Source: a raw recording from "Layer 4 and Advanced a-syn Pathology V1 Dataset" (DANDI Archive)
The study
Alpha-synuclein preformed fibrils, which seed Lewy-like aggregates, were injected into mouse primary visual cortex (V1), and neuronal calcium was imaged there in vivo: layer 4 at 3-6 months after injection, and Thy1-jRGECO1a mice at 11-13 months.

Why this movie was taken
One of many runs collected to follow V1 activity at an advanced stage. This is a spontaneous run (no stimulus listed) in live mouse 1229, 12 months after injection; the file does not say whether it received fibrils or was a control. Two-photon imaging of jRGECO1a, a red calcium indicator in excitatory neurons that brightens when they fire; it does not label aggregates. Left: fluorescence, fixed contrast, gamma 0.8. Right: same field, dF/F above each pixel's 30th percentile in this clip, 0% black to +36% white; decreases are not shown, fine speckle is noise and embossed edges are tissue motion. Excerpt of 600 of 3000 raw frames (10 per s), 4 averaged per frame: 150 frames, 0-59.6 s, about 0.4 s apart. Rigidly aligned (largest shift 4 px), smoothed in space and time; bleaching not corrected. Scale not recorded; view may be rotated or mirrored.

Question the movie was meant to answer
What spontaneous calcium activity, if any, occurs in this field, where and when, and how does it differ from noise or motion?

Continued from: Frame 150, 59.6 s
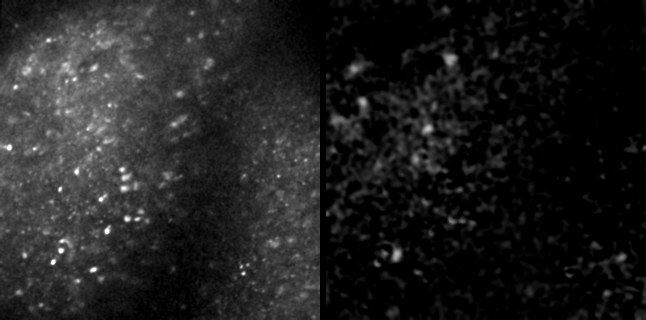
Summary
Excitatory V1 neurons admit calcium when they spike. jRGECO1a brightens as calcium accumulates during a burst, then fades as it is cleared, with half-decays of about 0.11-0.18 s in V1 of Thy1 lines under anaesthesia (PMC6181368). With no stimulus listed, this firing reflects ongoing cortical activity and perhaps behavioural state.

Over the minute, scattered neurons on both sides of the dark band, probably a vessel shadow, fired mostly at their own times, typically for about a second. Strong bursts occurred in the upper-left tissue at 12.4-13.6, 20.0-20.4, 42.4 and 44.0 s, beyond the band at 12.0, 30.4, 37.6-38.4, 44.0 and 58.4 s, and lower left at 13.2, 20.4-21.6, 44.4-45.6, 51.2 and 58.0 s. One upper-left cell stayed active from about 14.0 to 20 s. Small groups overlapped, but at most 7 of 80 sites were clearly active at once and no field-wide burst occurred. The upper-left tissue was quieter in the last 12 s until a group fired at 59.6 s.

Neuropil on the two sides rose and fell independently (correlation about 0), not as mirror images. At 26.0-27.2 s the left territory dimmed by about 11% behind a sharp oblique border while stable bright spots inside it did not dim, so a real local silence is likelier than motion.

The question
The movie answers this largely. Sparse, asynchronous somatic activity is clear: sites brightened well above their surroundings 116 times and never dipped as far below. Events are compact and filled, last several frames, and sometimes brighten the body in the fluorescence, as at 12.8, 37.6 and 44.0 s. Noise is finer and inconsistent; motion makes slivers and rings around stable spots, with lateral shifts of half a pixel or less. Neuropil swings are mostly not motion: stable spots barely follow them, and more cells light up when their own side's neuropil is bright, not the other side's. Small swings and weak events remain uncertain, and the dark band mostly follows the far side. With treatment unknown for every animal, nothing can be concluded about alpha-synuclein.

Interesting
1. Two neuropil territories meet at a border along the near flank of the dark band, where correlation falls abruptly; it shows most starkly at 26.8 s and is also found when that episode is left out. In V1 neuropil is usually coherent over at least 200 µm (PMC5519560), and another run of this mouse, apparently another field, behaves as one territory. The independence is fairly sure; whether it marks an area border, different depths or altered wiring is a guess. Retinotopic mapping and a depth stack of this field would separate these.

2. Some neurons burst again and again, such as a far-side cell at 30.4, 34.0, 37.6 and 58.4 s and an upper-left one at 12.4, 20.0 and 44.0 s. The most active fifth of sites supplied about half of the clear activity. One cell stays raised for six seconds and strengthens at 17.2 s, which favours continued spiking over slow clearance. Recurrence is sure; whether it is abnormal is not. Traces from all 3000 frames in fibril and control mice would test this.

3. Many very bright, compact spots barely change. jRGECO1a is known to collect in lysosomes (PMC4846379, PMC6181368); lipofuscin is another possibility. They are not firing somata, but their identity here is unsure. Spectral or lifetime imaging, then staining for LAMP1 and phosphorylated alpha-synuclein, would identify them.

